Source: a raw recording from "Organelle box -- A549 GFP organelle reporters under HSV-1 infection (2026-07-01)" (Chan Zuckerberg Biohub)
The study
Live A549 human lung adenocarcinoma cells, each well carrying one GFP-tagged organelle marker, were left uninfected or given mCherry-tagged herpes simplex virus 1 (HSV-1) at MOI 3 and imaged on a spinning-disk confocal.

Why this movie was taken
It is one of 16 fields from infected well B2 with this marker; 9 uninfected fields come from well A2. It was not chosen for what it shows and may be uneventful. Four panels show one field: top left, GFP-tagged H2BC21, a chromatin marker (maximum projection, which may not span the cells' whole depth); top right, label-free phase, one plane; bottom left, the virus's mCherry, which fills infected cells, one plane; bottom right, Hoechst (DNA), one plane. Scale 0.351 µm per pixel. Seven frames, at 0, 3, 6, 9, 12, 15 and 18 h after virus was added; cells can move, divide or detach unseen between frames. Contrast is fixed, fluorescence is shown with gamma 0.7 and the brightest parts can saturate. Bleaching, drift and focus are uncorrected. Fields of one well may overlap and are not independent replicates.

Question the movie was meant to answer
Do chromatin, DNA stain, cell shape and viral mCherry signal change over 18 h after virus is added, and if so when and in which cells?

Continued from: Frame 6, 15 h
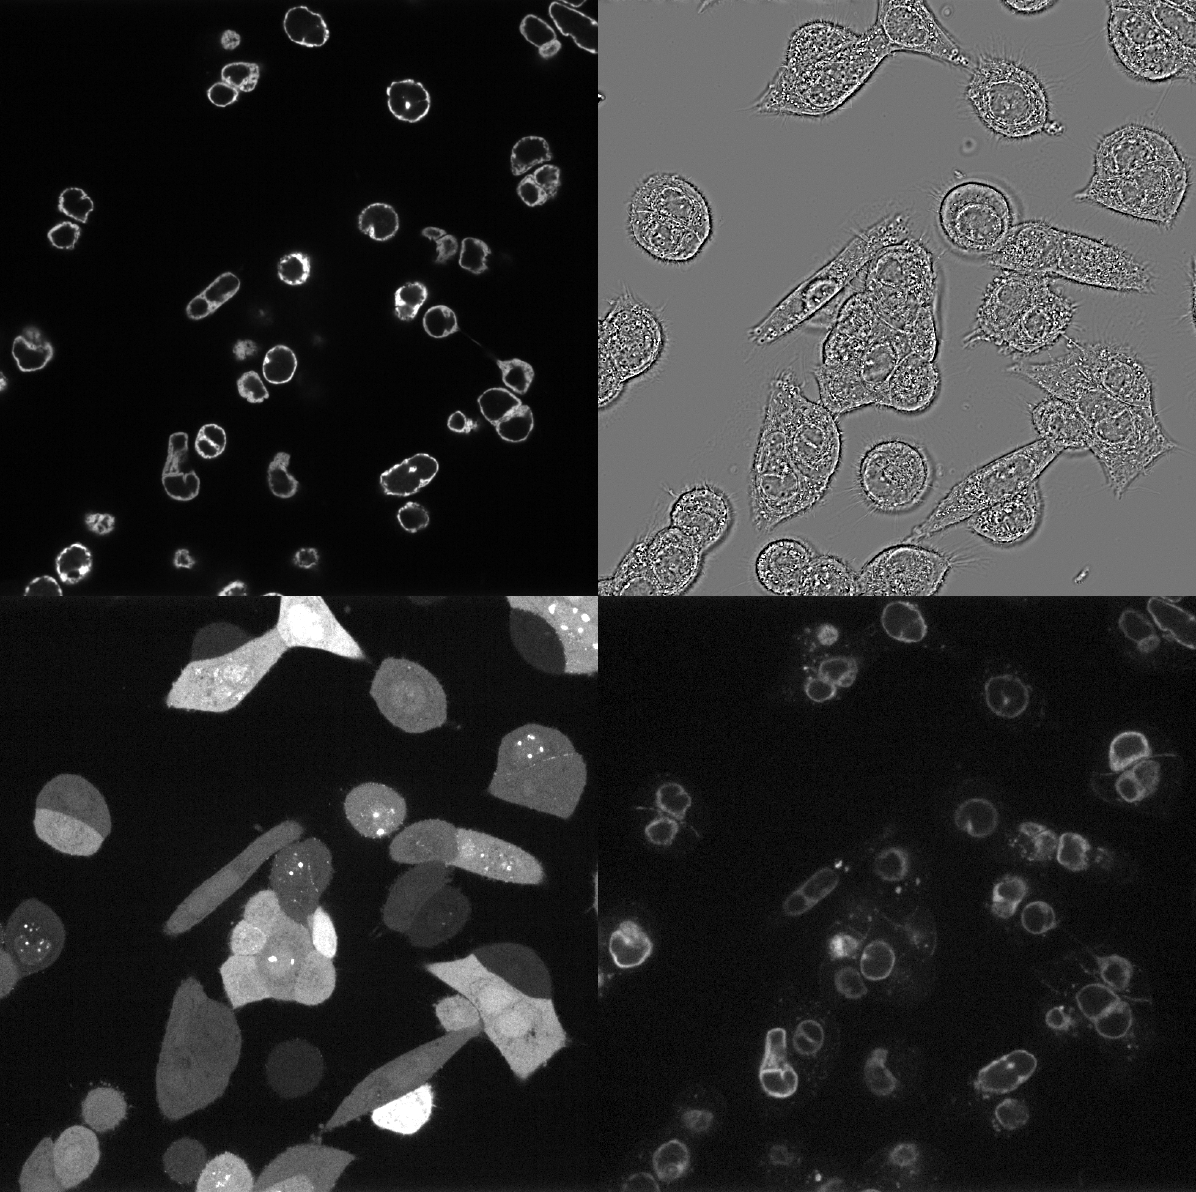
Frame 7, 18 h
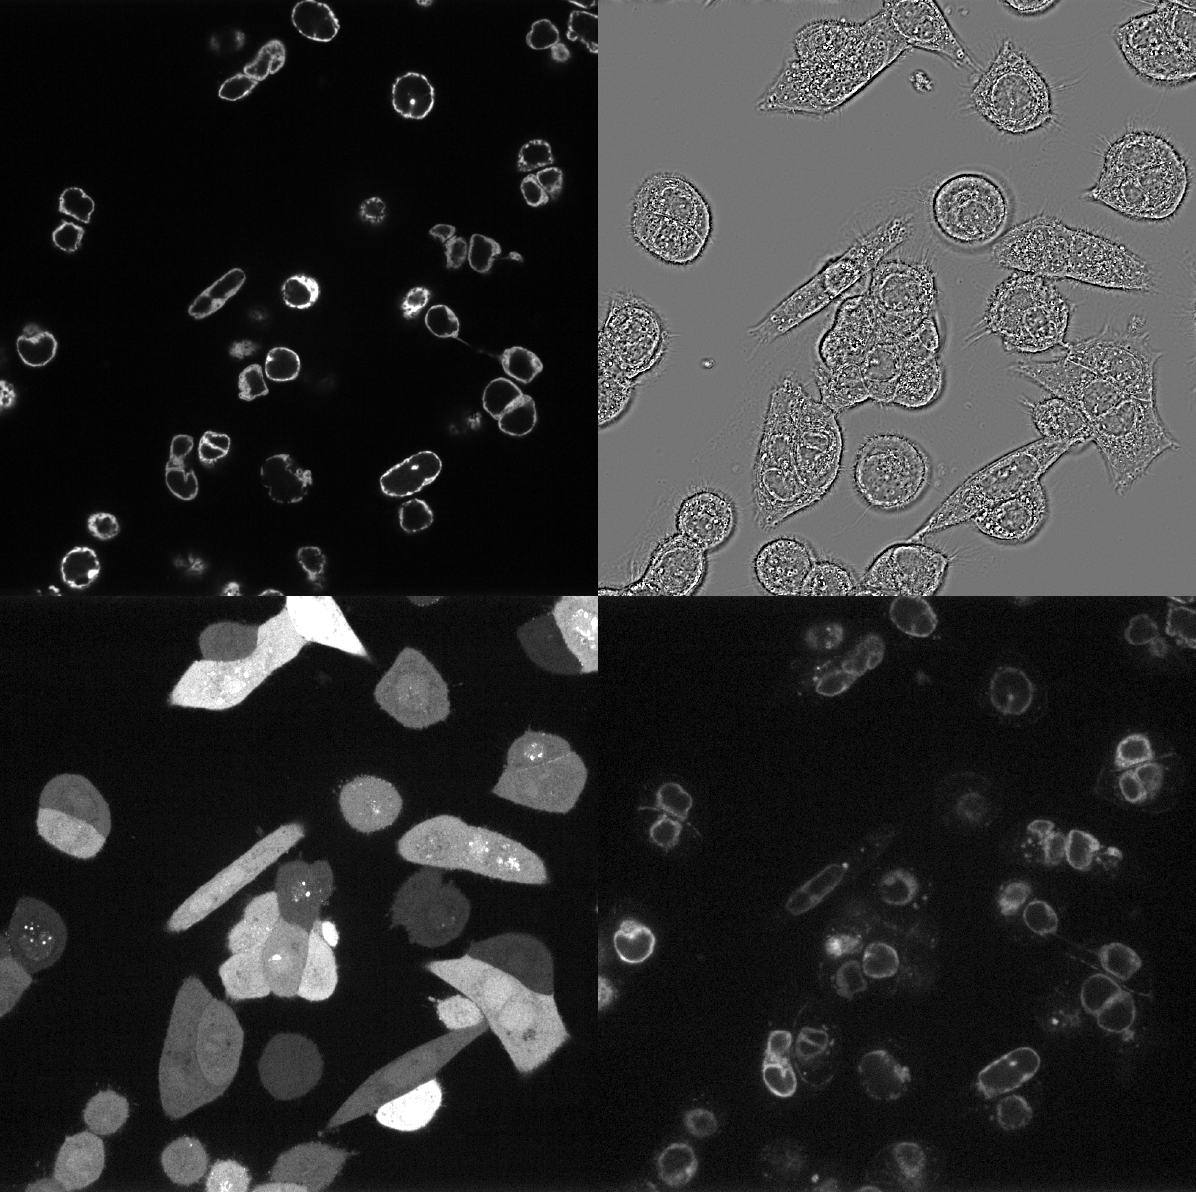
Late infections keep progressing while the early-infected cells mostly persist. The round cell below the island has become the clearest latecomer: its bent nucleus has expanded into a broad hollow with patchy H2B and Hoechst at its edge, and its mCherry has doubled though it is still dim, consistent with replication compartments enlarging. The elongated cell beside the island has brightened strongly, so viral expression is still climbing there.

In the elongated right-hand pair, the dim and bright halves now share one mCherry level and the boundary has gone, with separate nuclei remaining. Fusion is possible, since HSV-1 glycoproteins can fuse membranes, but the dim half was already rising steeply and the large puncta still lie mainly in one half, so independent catching up is at least as likely. The two cells just below the island, equal at 15 h, now differ across a clear border, which shows that equal brightness does not prove fusion.

The bright cell at the island's edge has shrunk to a small remnant, probably dying or being squeezed out, and a small cell beside the bright binucleate cell shows only dim H2B fragments where it had a ring. The isolated round cell's H2B ring has become a small mottled patch. It showed a similar patch at 6 and 9 h before the ring appeared, and a rounded nuclear outline persists in phase, so this is probably the nucleus's lower cap as the cell rises rather than nuclear collapse.

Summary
HSV-1 delivers its genome to the nucleus, where viral gene expression and DNA replication take over the space held by host chromatin. At 0 h these A549 cells are spread, mCherry-negative and in interphase, with mottled H2BC21-GFP. One cell shows faint mCherry at 3 h, about fifteen by 6 h, most by 9 h and nearly all by 12 h; a last clear holdout is barely positive at 12 h and plainly so at 15 h. As infection advances, nuclei open into cavities that enlarge and often appear to merge, leaving H2B and Hoechst in a thin rim. Replication compartments probably fill these hollows, although no viral replication marker shows them directly; in other work H2B is displaced as ICP4-marked compartments expand (PMC6832731). Cells retract and the island breaks up by 6 h, partly ahead of visible mCherry. Later, some stay round, some respread and a few shrink or disappear. The earliest-expressing cell persists, and its crumpled nucleus becomes a rounded hollow. Most infected cells therefore remain in place at 18 h while expression still rises in some.

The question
All four change. mCherry rises asynchronously, mainly between 6 and 12 h, with latecomers at 15–18 h. Chromatin moves to the nuclear edge in mCherry-positive cells at 6 h and in most nuclei by 12–15 h. Hoechst adopts the same rim, which supports real chromatin displacement. Shape changes earliest and least specifically: cells cover about 70% of the field at 0 h, 54% at 6 h and little less afterwards, and mCherry-negative cells also retract. Two uninfected fields instead fill from about 70% to 90–96%, keep dividing, stay mottled and show no mCherry, and a second infected field behaves like this one, so retraction and hollowing go with infection. Total H2B signal falls to about a third here but rises in the uninfected fields. Whole-field Hoechst drops by about 70% by 6 h here but by less than 10% without virus, so bleaching alone cannot explain it. The comparison rests on one well each, some nuclei leave the imaged depth, and three-hour gaps blur the order of events within a cell. The 6, 9 and 15 h frames show the sequence best.

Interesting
1. Chromatin displacement is uncoupled from reporter level. The lower-left nucleus had cavities at 6 h before clear mCherry, and dim and bright neighbours both end hollow. Reporter maturation may lag, or genome number may vary. I am fairly sure of the pattern. Frequent imaging with an ICP8 or ICP4 marker, with and without a viral polymerase inhibitor, would test it.

2. Thin Hoechst lines, without matching H2B, appear along the borders of paired cells; they are faint at 9 h, clear by 12 h and stronger at 15–18 h, and were not seen in two uninfected fields. They could be viral DNA in virions delivered to junctions, a known HSV-1 behaviour that depends on gE/gI (PMC8704881), or dye trapped between cells. I have low confidence in the cause. Capsid staining, viral-genome FISH, DNase treatment and a gE-null virus could separate these.

3. The right-hand pair has a sharp mCherry border at 15 h and one shared level at 18 h. This could be late fusion, with low to moderate confidence: its dim half was already rising steeply, puncta stay in one half, and a pair at the right edge equalised while keeping its border. A membrane marker, photobleaching one half to look for exchange, and blocking viral fusion would test it.

